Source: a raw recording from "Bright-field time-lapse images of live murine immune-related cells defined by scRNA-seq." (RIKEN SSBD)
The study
The depositors filmed single live mouse cells, then isolated each with an automated cell picker and profiled it by single-cell RNA sequencing, which gave its type. One set covers three cell lines (T cell, leukemia, hematopoietic progenitor); the other covers primary blood CD4+ T, CD8+ T and B cells.

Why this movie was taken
It is one of many recordings collected to pair label-free images with sequencing-defined cell types; it was not chosen for a particular event. It shows one cell assigned to the hematopoietic progenitor line, imaged in a mixture of the three lines (inferred from the file name). Greyscale bright field, Nikon Ti2-E, 20x objective, one focal plane; there is no fluorescent marker, and brightness is optical contrast that depends on focus. 30 frames, 1 min apart, 0 to 29 min. The field is a 32 x 32 µm crop, enlarged 4x from 100 x 100 px (0.08 µm per pixel as shown), with fixed contrast and no frames dropped or averaged. The crop appears re-centred on the cell (inferred), so travel cannot be read. No treatment, stimulus or control is recorded; medium, temperature and substrate are unknown.

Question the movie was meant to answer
No specific question is stated for this movie; what can be seen of the cell's outline, size and internal texture over 29 min, and does any of it change?

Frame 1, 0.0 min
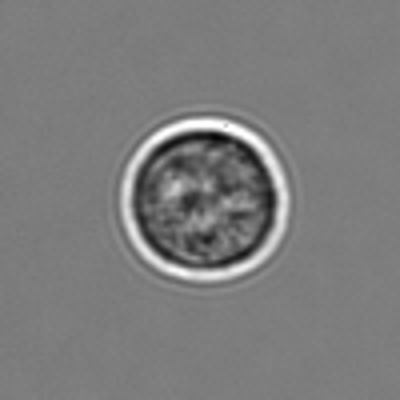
The system is a single mouse blood-forming progenitor, identified by sequencing after filming and imaged in a mixture with T-cell and leukemia lines. Cells of this kind typically have a large nucleus, a modest cytoplasm packed with ribosomes and mitochondria, and an actin-myosin cortex under the plasma membrane. In other non-adherent blood cells, cortical tension and internal pressure round the cell up, while local actin polymerisation or cortical weakening produces ruffles, a uropod or blebs. No stimulus is recorded, so the film probes baseline behaviour: whether the cell holds its shape and volume, polarises, divides or deteriorates over half an hour.

At the start the progenitor is rounded and unpolarised. Its outline is nearly circular, about 11 to 13 µm across depending on where the edge is drawn within the diffraction rim, with no protrusion, bleb or cleavage furrow. Such a smooth, refractile edge suggests an intact membrane under even cortical tension, with little or no spreading on the substrate. The interior is finely mottled, probably from organelles and nuclear texture overlapping through the cell's depth; no nuclear boundary can be traced, and individual patches also depend on focus. Roundness alone fits interphase in a non-adherent cell or mitosis, and no chromosome plate is evident to favour the latter.

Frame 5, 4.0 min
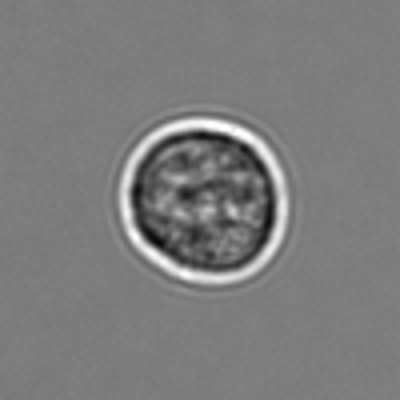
The progenitor's cortex is no longer evenly rounded: one stretch of the cell edge has become active while the rest stays smooth. The margin there is slightly angular at 2 min, carries a shallow bulge with a notch beside it at 3 min, and has drawn into a flattened facet by 4 min. A deformation confined to one sector suggests a local imbalance between cortical tension and internal pressure. It is probably a small bleb or ruffle that actomyosin then pulled in; in other cells blebs expand for about 10 to 30 s and retract over 1 to 2 min (PMC4632591), so one-minute sampling cannot show how the bulge formed.

Overall diameter changes by only about 2 to 3%, so this looks like reshaping without obvious swelling or shrinkage. The mottling is partly preserved from one minute to the next, and between 3 and 4 min it turns by roughly 15° as a unit. The cell contents are therefore not being reshuffled each minute; the cell, or its interior, rocks slightly in the plane. So small a turn cannot by itself replace a bulge and notch with a facet. No stable front or rear has formed, and no cleavage furrow is present.

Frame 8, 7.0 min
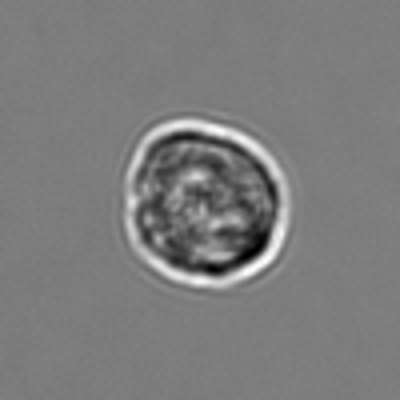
The progenitor's cortical activity now involves several parts of the cell edge instead of a single sector. The facet at 4 min had largely rounded out by 5 min, leaving a slight notch nearby, so that deformation was short-lived and reversible. At 6 min the cell is slightly elongated, and by 7 min its outline is many-sided, with flattened stretches on opposite flanks separated by blunter corners; one flank dips inward by 0.1 to 0.2 µm. Actomyosin is probably tightening and relaxing in shifting patches, while internal pressure pushes out the weaker stretches between them. The mottling stays recognisable and turns by only about 15° between 6 and 7 min, so turning an existing irregularity into a new position explains little of this sequence, though tilt may contribute.

The cell's width remains similar, giving no sign of marked swelling or shrinkage. By 7 min its refractile rim is dimmer, most of all along the dipping flank, and its interior more contrasted, with a dark crescent beneath the opposite flank; the cell may have changed height or tilted, but a focus shift could do the same. None of the corners has yet become a lasting front or uropod.

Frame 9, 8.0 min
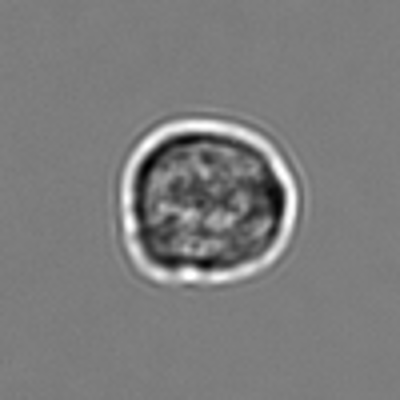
The progenitor is still remodelling its cortex: at 8 min it is at least as deformed as at 7 min, but its corners and flats now lie elsewhere. One flank carries a blunt shoulder over a dark crescent. Toward the other side a second corner has formed between a straight flank and a flattened stretch, which dips slightly inward near a small bright notch. Probably actomyosin has relaxed along some of the earlier facets and is holding in the flattened stretch, while pressure pushes out the shoulder and corner, perhaps as low, broad blebs.

In-plane rotation does not account for the new pattern well. The mottling appears to turn by only about 10°, whereas the dark crescent, if it is the same feature, lies about 50° further round in the opposite direction; tilt remains possible.

The cell gains about 0.6 µm along the shoulder axis and loses about 0.5 µm across it, which suggests reshaping, though its profile is also about 6% larger. With the cell's height unseen this need not mean swelling. Its rim has brightened again, so the dimmer rim at 7 min was a passing change in height, tilt or focus.

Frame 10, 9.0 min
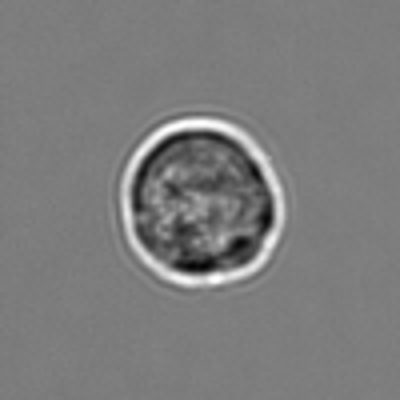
The progenitor has pulled in the blunt shoulder seen at 8 min and is now bulging along a neighbouring stretch of its edge. The cell has shortened by about 0.8 µm along the shoulder axis and widened by about 0.4 µm across it, and the previously flattened stretch has rounded out. The new bulge is low and broad, pinched by a bright notch at each end, with a dark band separating a thin, smooth-looking zone from the mottled interior. That arrangement suggests a small bleb, where pressure pushes membrane and fluid cytoplasm past a weakened cortex; a ruffle or fold seen edge-on could look similar.

The cell has probably also rocked in the plane. Its mottling turns by roughly 20 to 25°, and the bright rim spot shifts by a similar angle in the same direction. The shoulder's dark crescent shifts the opposite way, if it is the same feature, so the turn cannot have carried the old shoulder round to become the new bulge. The profile is about 7% smaller, undoing the gain at 8 min; this need not mean volume loss, since the cell's height is unseen.

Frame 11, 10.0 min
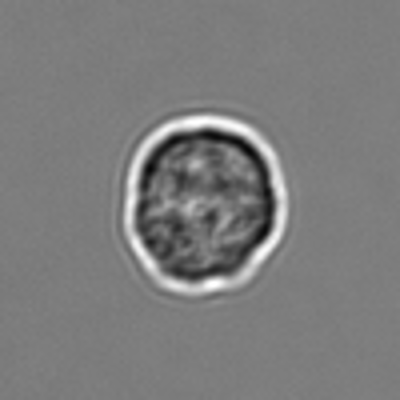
The progenitor has drawn in the low bulge seen at 9 min and lengthened along the axis through its narrowed end. The bulging stretch is now a nearly straight facet, and the dark band that set it off from the mottled interior is gone. Loss within a minute fits a small bleb whose cortex reassembled and contracted, though a fold tilting out of profile could look similar.

A second flattened stretch lies on the opposite flank, so the cell tapers toward a blunt end that still carries the bright notch. Actomyosin is probably tightening both flanks and pushing cytoplasm lengthwise: the cell gains roughly 0.8 to 0.9 µm along this axis with little change in width. The mottled interior turns by nearly 20° while the notch stays within a few degrees of its place. The notch is thus not simply carried with the contents, which favours local reshaping of the cortex on top of a modest turn. Meanwhile, a flattened stretch on the far side has rounded out.

The taper could be early polarisation, but earlier corners faded within minutes. The rim and the dark band inside it are broader and the profile is 5 to 7% larger, possibly from focus or cell height.

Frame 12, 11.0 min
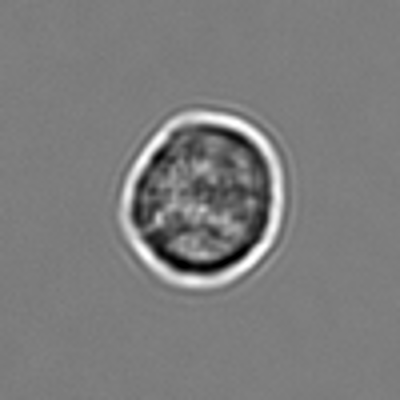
The progenitor has smoothed its narrowed end and shifted the deformation to the other end of the cell, so the taper at 10 min now looks less like early polarisation. The bright notch is gone and that end is a fuller curve, though shallow flattening remains beside it. Cortical tension there has probably evened out, allowing internal pressure to fill the indentation.

Toward the opposite end, a flattening that was short and shallow at 10 min has spread further round the flank into a nearly straight facet ending at a blunt shoulder. Actomyosin may be contracting along this facet, with cytoplasm pushing into the shoulder. A turn or tilt between frames could also shift one edge profile round the cell, and the mottling is too changed to follow.

Length falls by about 0.3 to 0.4 µm and width hardly changes, so the cell shows no clear swelling or shrinkage. A broad dark crescent now underlies the smoothed end; it may reflect local height, tilt or focus, and is not evidence of a separate cell compartment.

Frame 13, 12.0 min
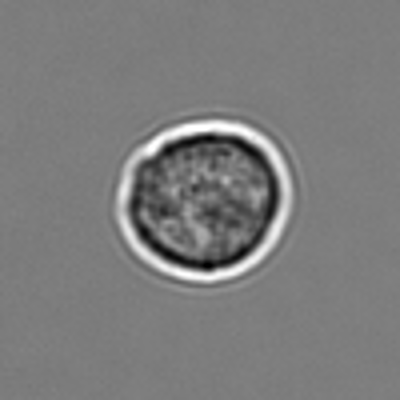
The progenitor has swung its long axis round by about 55 to 60° within a minute. In the old frame of reference it is about 1.2 µm shorter and 1 µm wider, but its longest and shortest diameters and its projected area are almost the same as at 11 min. Much of this change therefore looks like the elongated shape moving round the cell. The whole outline superimposes well after a turn of about 50°, and the mottling, matched less securely, suggests a turn of about 40° in the same direction. An in-plane turn of the cell is a good explanation for most of the axis switch; a cortical deformation travelling round the edge could look similar.

Local reshaping accompanies it. The straight facet on the flank is now broken by a sharp, bright notch, with a low, rounded bulge next to it. Probably the cortex stayed tight or folded at the notch while pressure pushed out a weaker neighbouring stretch, and a turn alone would not make that notch.

The broad dark crescent has become a more even band around most of the cell, supporting a passing effect of height, tilt or focus. The elongation seen since 10 min has not become an axis fixed in direction.

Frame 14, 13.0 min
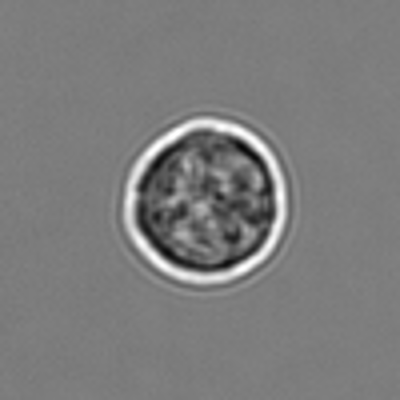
The progenitor has lost its sideways elongation and become nearly as wide as it is long, while its cortical deformation now appears further round the edge. The sharp notch at 12 min has opened out and the bulge beside it has been drawn in, leaving a nearly straight flank that leads to a new blunt corner. Beneath this corner the dark inner band fades, and a bright rim spot marks its far side. This could be another low bleb, with actomyosin tightening the flank while pressure pushes out a weaker neighbouring stretch.

The order of bulge and notch along the edge is preserved, as if the pair had been carried round. The mottling gives no sign of a further turn in that direction, and weakly suggests a small turn back. A travelling cortical deformation or fresh local reshaping therefore fits better than rotation of the whole cell, and a turn in the plane could not remove the elongation anyway.

The cell narrows by about 1.1 µm but lengthens by only 0.3 µm, so its profile is about 6% smaller; unseen height prevents reading this as volume loss. The interior mottling is coarser and more contrasted, possibly from organelle movement, tilt or focus.

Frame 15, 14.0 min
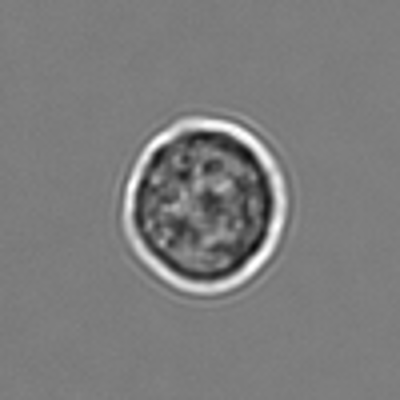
The progenitor has lengthened again by about 0.8 µm through the blunt corner and the opposite end, with almost no change in width. Actomyosin is probably tightening the flanks and displacing cytoplasm lengthwise. The far end supports this: it now bulges outward between two flattened stretches, as a blunt taper without a distinct protrusion.

The corner has widened into a low shoulder extending back toward the formerly straight flank, which is now curved and meets the shoulder at a shallow indentation. Pressure may be pushing out a weak stretch of cortex there. The shoulder spreads back toward the flank where the 12 min notch lay, so the deformation is not simply travelling round the edge in one direction. The mottling, only weakly matched, gives no sign of a turn; tilt remains possible.

The dark band has returned beneath the corner, so its fading did not mark a lasting bleb. The profile has regained most of the area lost at 13 min, which argues against progressive shrinkage, and the mottling is again finer and softer, perhaps through focus. This axis resembles the one at 10–11 min, but its persistence is untested.

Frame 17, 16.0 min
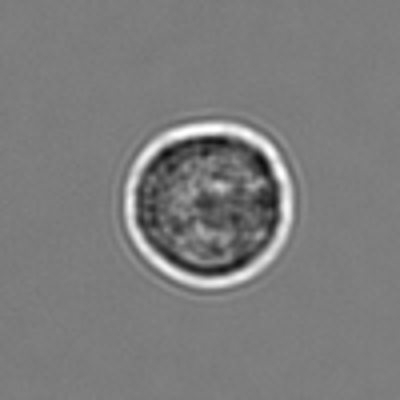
The progenitor has rounded up again, giving up the lengthening seen at 14 min. The low shoulder is largely absorbed by 15 min with little change in length. Most of the shape change follows by 16 min, when the cell has become about 0.8 µm shorter and 0.3 to 0.4 µm wider than at 14 min. Actomyosin has probably relaxed along the flanks and let cytoplasm move back sideways. The nearly unchanged projected area supports redistribution rather than clear swelling or shrinkage.

Local remodelling continues: a corner beside the former shoulder at 15 min softens into a shallow flattening with a bright rim spot by 16 min, while one flattened flank near the far end persists.

A dark central patch with a brighter patch beside it keeps roughly the same arrangement across all three frames, as does the mottling in general, which turns by no more than about 10°. A large in-plane turn is therefore unlikely here, though tilt remains possible. The 14 min axis was therefore another short-lived elongation, not stable polarity.

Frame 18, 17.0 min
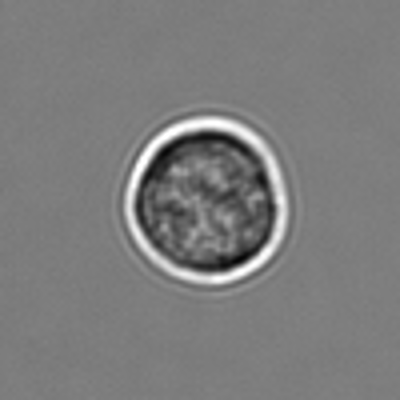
The progenitor keeps remodelling its cortex after rounding up, and the shallow flattening at 16 min has lengthened into a nearly straight flank. Actomyosin is probably tightening along this stretch. The cell narrows by roughly 0.3 µm with almost no change in length, so it tapers slightly toward the end beside the flank. This is smaller than the earlier elongations and gives no clear sign of volume loss.

A bright rim spot, a dark patch under the flank and a bright patch inside it all appear further round the edge in the same direction. The spot seems to move furthest, and the flattened flank across the cell stays almost in place. If these are the same features, a travelling cortical deformation or local flow fits better than the whole cell turning in-plane, though a small turn or tilt could contribute.

The central dark-and-bright pair is no longer recognisable with confidence, so its steadiness from 14 to 16 min cannot be extended to this interval.

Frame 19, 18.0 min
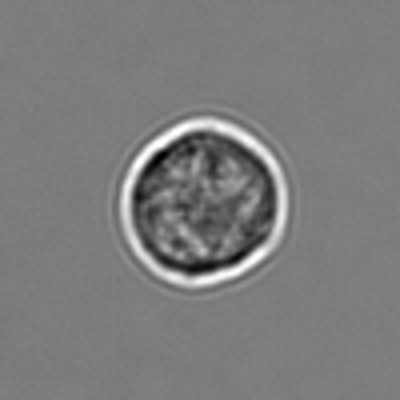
The progenitor has returned to a many-sided outline, with its cortex now deformed at several places at once. The nearly straight flank at 17 min has rounded outward, so tightening there probably relaxed within a minute. Meanwhile, two stretches flanking the narrower end have flattened, and another has straightened beside the opposite end, leaving blunter corners between them. None of these stretches dips measurably inward. Shifting actomyosin contraction, with pressure filling the looser stretches, would produce this pattern, which is a milder version of the one at 7 min.

The cell regains roughly 0.2 to 0.3 µm in both width and length, giving no sign of shrinkage. An in-plane turn could carry the old facet to a new position, but it would not by itself add facets; tilt remains possible. The bright rim spot is no longer distinct, so the travelling deformation suggested at 17 min cannot be followed further. The interior now shows short bright streaks around a smoother patch, but with no traceable boundary this cannot be called a nucleus, and focus may contribute.

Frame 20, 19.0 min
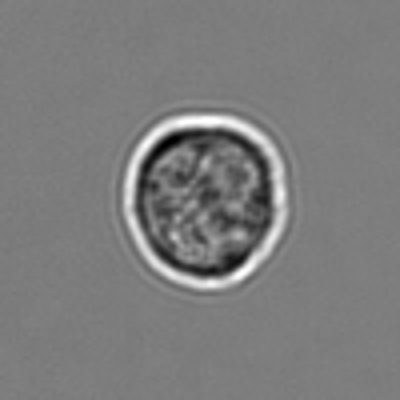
The progenitor has relaxed its narrow end and now tapers slightly the opposite way, so cortical tension has probably shifted toward the other half of the cell. Both flattened flanks beside the old narrow end have filled out into one broad curve. Toward the opposite end the flanks converge, and one facet has steepened and gained a small notch between low bulges. Actomyosin is probably pulling in there while pressure refills the loosened end. The cell lengthens by about 0.4 µm and narrows by 0.2 to 0.4 µm, and its profile is 4 to 5% larger; with height unseen, this is no firm sign of volume change.

Two dark patches under the edge, if each is the same feature, shift in opposite directions round the cell, so a simple in-plane turn fits poorly; tilt remains possible. The streaks around a smoother patch have given way to finer granules and a fuller dark inner band, partly perhaps through focus, which further weakens any reading of that patch as the nucleus.

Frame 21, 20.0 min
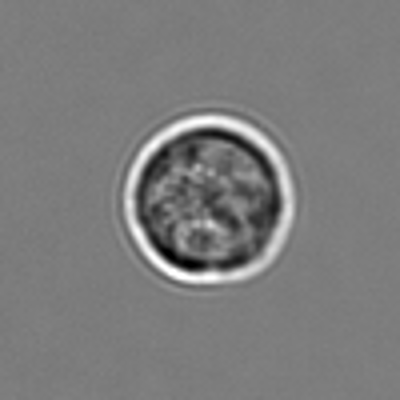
The progenitor has rounded up to a nearly circular profile, so the cortical tension that pulled in its tapered half at 19 min has probably relaxed and evened out. The notched facet has filled outward and the converging flanks have opened, leaving only shallow flattening beside the former taper. The cell widens and shortens by roughly 0.5 µm each with almost no change in projected area, which fits cytoplasm flowing back sideways rather than swelling. The mottling is still recognisable and has turned by about 15°. In-plane turning cannot erase a taper and a notch, and tipping up of the long axis would not by itself widen the cell, though tilt may contribute. The taper was thus another reversible deformation and not lasting polarity.

Inside, a pale oval ring about 3 to 4 µm across surrounds a darker core near the former tapered end. It could be an organelle cluster, a vacuole or part of the nucleus coming into focus; one frame cannot decide.

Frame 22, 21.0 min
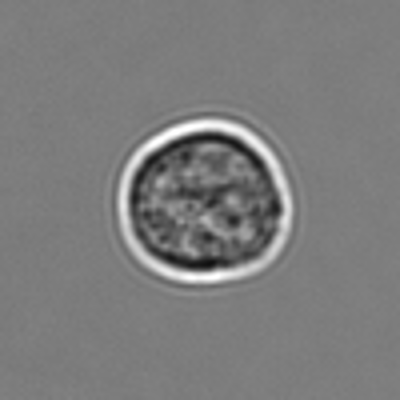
The progenitor has lost its nearly circular profile within a minute, so the even cortical tension inferred at 20 min was only a brief pause in remodelling. Two stretches have flattened on either side of the end opposite the 19 min taper, leaving a blunt apex between them. One of these facets runs to a new corner on the flank, marked by a small bright notch. Actomyosin is probably tightening along both facets while cytoplasm is pushed sideways: the cell widens and shortens by about 0.4 µm each with similar projected area, giving no clear swelling or shrinkage.

The mottling keeps its arrangement through this change, turning by only about 5°. The outline therefore reshapes around contents that largely stay in place, which favours local cortical change over a large turn or tilt.

The pale ring has lost contrast and no longer reads as a ring, but a dark patch remains close to where its core lay. A sharper dark spot in a paler patch nearer the notched flank lies close to a dark patch that was already beside the ring at 20 min, so it is probably not the core displaced. A bright border that fades within a minute gives no support for a stable vacuole or nuclear boundary, and focus may contribute.

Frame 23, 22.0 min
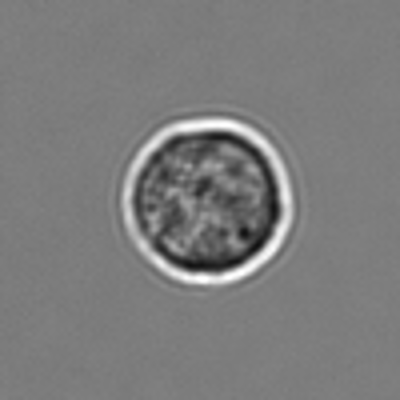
The progenitor is again redistributing tension around its cortex, replacing the blunt apex at 21 min with a nearly straight facet between two corners. Actomyosin has probably tightened across the apex while relaxing in the flanking facets, one of which has filled into a fuller curve. Near the other end, two stretches have flattened, and the bright notch on the flank has softened into a shallow dip beside its corner. The cell narrows by roughly 0.3 µm and lengthens by about 0.2 µm, too little to indicate volume loss while its height is unseen.

The flank corner stays almost in place as the apex flattens, which favours local reshaping over a large in-plane turn. A compact dark spot now lies about 1.5 µm closer to the edge, if it is the spot seen near the notched flank at 21 min. Most of this is outward movement, which fits cytoplasmic transport or tilt better than in-plane rotation. The spot is probably a granule or vesicle. The mottling around it is no longer securely matched to 21 min, so its identity between frames stays uncertain.

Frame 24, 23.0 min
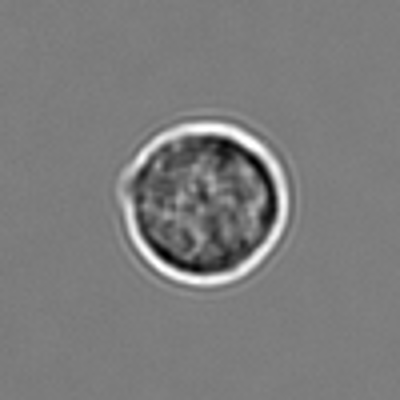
The progenitor has pushed out its first distinct protrusion, so local cortical activity now goes beyond the facets, notches and low shoulders seen so far. On a flank that was smooth at 22 min, a small cap about 2 µm wide projects roughly 0.7 µm beyond the cell body. It is pale, lacks visible granules and interrupts the refractile rim, so it is probably thin and fluid-filled. A small bleb fits best, with pressure lifting membrane where the cortex weakened or detached; a ruffle seen edge-on could look similar, and a protrusion already present above or below the focal plane could have tilted into view.

Elsewhere, the straight facet and flank corner have rounded out while a neighbouring stretch has flattened, so contraction still shifts. The body is about 0.3 to 0.5 µm smaller in both directions; the cap is too small to account for this, and unseen height or focus may. A central dark patch and the fainter peripheral spot, if the same features, shift roughly the same way, arguing against a large in-plane turn. One protrusion does not establish polarity or deterioration.

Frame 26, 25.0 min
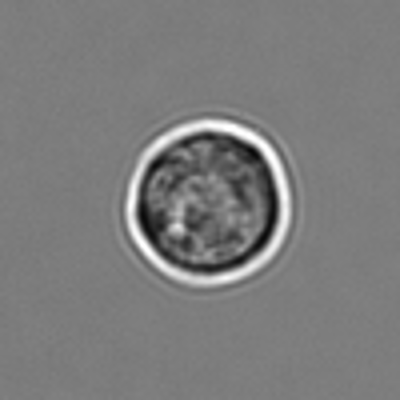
The progenitor has taken back its first distinct protrusion: the small cap at 23 min is gone by 24 min, and a continuous refractile rim closes over its site. It was also absent at 22 min, so it lasted less than two minutes. That fits a bleb whose actomyosin cortex reassembled and pulled the membrane in, over a time like that in other cells (expansion in 10 to 30 s, retraction in 1 to 2 min; PMC4632591), with no persistent blebbing to suggest deterioration. The mottling at 24 min still resembles that at 23 min, turned in the plane by about 25°. Such a turn would carry a cap round the edge and not hide it, so a change at the cortex is likelier, though tilting out of profile remains possible.

The body regains roughly 0.3 to 0.5 µm in both directions by 24 min, so its smaller profile at 23 min was transient. It then narrows by about 0.3 µm while shortening slightly, and its taper gives way to a many-sided but nearly round outline. One flattened flank stays almost in place from 24 to 25 min, which favours local contraction there.

Near that flank, a bright streak at 24 min is replaced by a compact spot about 1 µm across. This is possibly one vesicle or granule changing position or focus.

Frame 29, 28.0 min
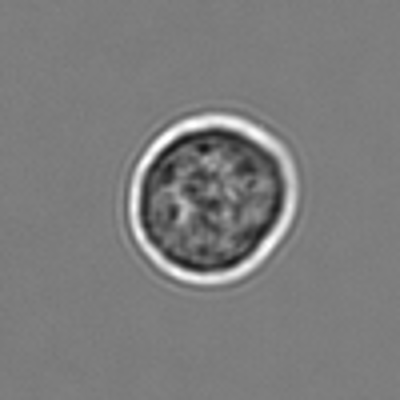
The progenitor keeps reshaping itself, with the most actively deformed part of its cortex changing each minute. At 26 min a straight flank joins two blunt corners, and the cell is about 0.7 µm wider with little change in length. By 27 min this flank has filled outward while the opposite end draws into a shallow apex. At 28 min that apex is rounded, and two nearly straight facets frame a low shoulder. Actomyosin is probably tightening along these facets while pressure pushes out the shoulder, where the rim is dimmer and the dark inner band weaker, perhaps as a broad, low bleb; tilt could look similar.

From 27 to 28 min the cell narrows by about 0.3 µm and lengthens by 0.4 to 0.5 µm with similar area, which suggests cytoplasm was redistributed. The larger profile since 25 min mostly reverses the narrowing then, so it does not establish swelling. The compact bright spot is lost by 26 min, leaving its identity as a vesicle or granule unsupported.

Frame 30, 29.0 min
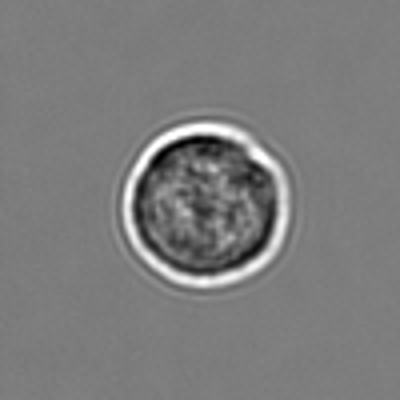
The progenitor has concentrated its cortical deformation at one side of the low shoulder, while tension elsewhere has evened out. Of the two facets framing the shoulder at 28 min, one has filled outward into a curve and the other has sharpened into a bright notch. Actomyosin has probably relaxed along the first and is pinching or folding the second, much like the notch at 12 min. The shoulder survives beside the notch, still with a weak inner band, so a low bleb remains possible.

A central dark patch and a dark-and-bright pair near the edge keep almost the same arrangement, if they are the same structures, arguing against a large in-plane turn. The cell shortens by up to 0.5 µm with little width change, giving no clear volume loss.

The film therefore ends with the progenitor still remodelling: over 29 min it shows reversible shape changes around a similar size, without division, lasting polarity or evident deterioration.

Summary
A rounded blood cell's shape reflects a balance between cortical actomyosin tension and internal pressure; in other cells, local imbalance produces facets, notches or blebs. This single progenitor, filmed without a recorded stimulus, began nearly circular and smooth (0 min). By 3–4 min one sector had bulged and flattened, and at 7–8 min deformation involved several sectors. The cell then elongated (10–11 min), swung its long axis round by about 55–60° (12 min), lost that elongation (13 min), lengthened again (14 min) and rounded up (16 min). It was many-sided at 18 min, nearly circular at 20 min and faceted by 21 min. A small cap, probably a bleb, appeared only at 23 min and was gone by 24 min. Reshaping continued to a sharp notch at 29 min. Shifting patches of contraction and relaxation, with cytoplasm redistributed between them, probably explain most of this sequence. The cell contents also rocked back and forth in the plane, typically by 10–25° in a minute, and a turn of perhaps 40° may account for much of the axis switch at 12 min. Actomyosin was not imaged, and tilt may contribute. No division or lasting polarity was seen.

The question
The movie answers this partly. The outline clearly changes, and reversibly: compare the smooth circle at 0 min, the tapered cell at 10 min, the rounded cell at 16 min, the faceted cell at 21 min and the notched cell at 29 min. Length and width each range over about 1.2 to 1.5 µm during the film, and projected area from about 4% below to 9% above its starting value, but area ends within about 1% of it. There is no net swelling or shrinkage in profile; volume is unknown because height is unseen. Internal texture changes more slowly than the outline: its pattern can be matched from minute to minute through the first 10 min and again at 14–16, 19–21 and 28–29 min, often with a small turn. It is largely lost within a minute at 16–19, 22–23 and 25–26 min, where organelle movement, tilt and focus cannot be separated. No nucleus can be traced. Another progenitor of the same set (plate11_67) also shifts between round and many-sided outlines and for about 10 min shows a broad pale veil that this cell never forms, while a leukemia cell (plate6_56) is strongly elongated for much of its film. The mild reshaping seen here is therefore one behaviour among several, and one cell cannot show what is typical of progenitors.

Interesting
1. The progenitor repeatedly lost its elongation within minutes (12–13, 14–16 and 19–20 min), which an in-plane turn cannot do. This could mean contractility fluctuates without a polarity cue to stabilise it. I am confident of the shape changes, less of the mechanism. Filming labelled myosin II and F-actin in three dimensions every few seconds, with and without blebbistatin, would test it.

2. A pale cap appeared at 23 min and vanished within a minute. It could be a bleb that rebuilt its cortex, and its lifetime fits blebs elsewhere (expansion in 10–30 s, retraction in 1–2 min; PMC4632591); my confidence is moderate, since it rests on one frame and tilt could mimic it. A membrane marker with labelled actin or ezrin should show membrane lifting before the cortex returns.

3. Bright notches recurred beside low bulges or shoulders (9, 12 and 29 min), and from 9 to 10 min one stayed in place while the contents turned by nearly 20°. They could be folds where tight cortex meets weaker cortex; in Dictyostelium, blebs form preferentially at concave stretches of the edge (PMC5532237). They could also be a structure turning in and out of view. My confidence in either is low. Tracking a sparse surface label together with an organelle label in three dimensions would show whether cortex and contents turn together.

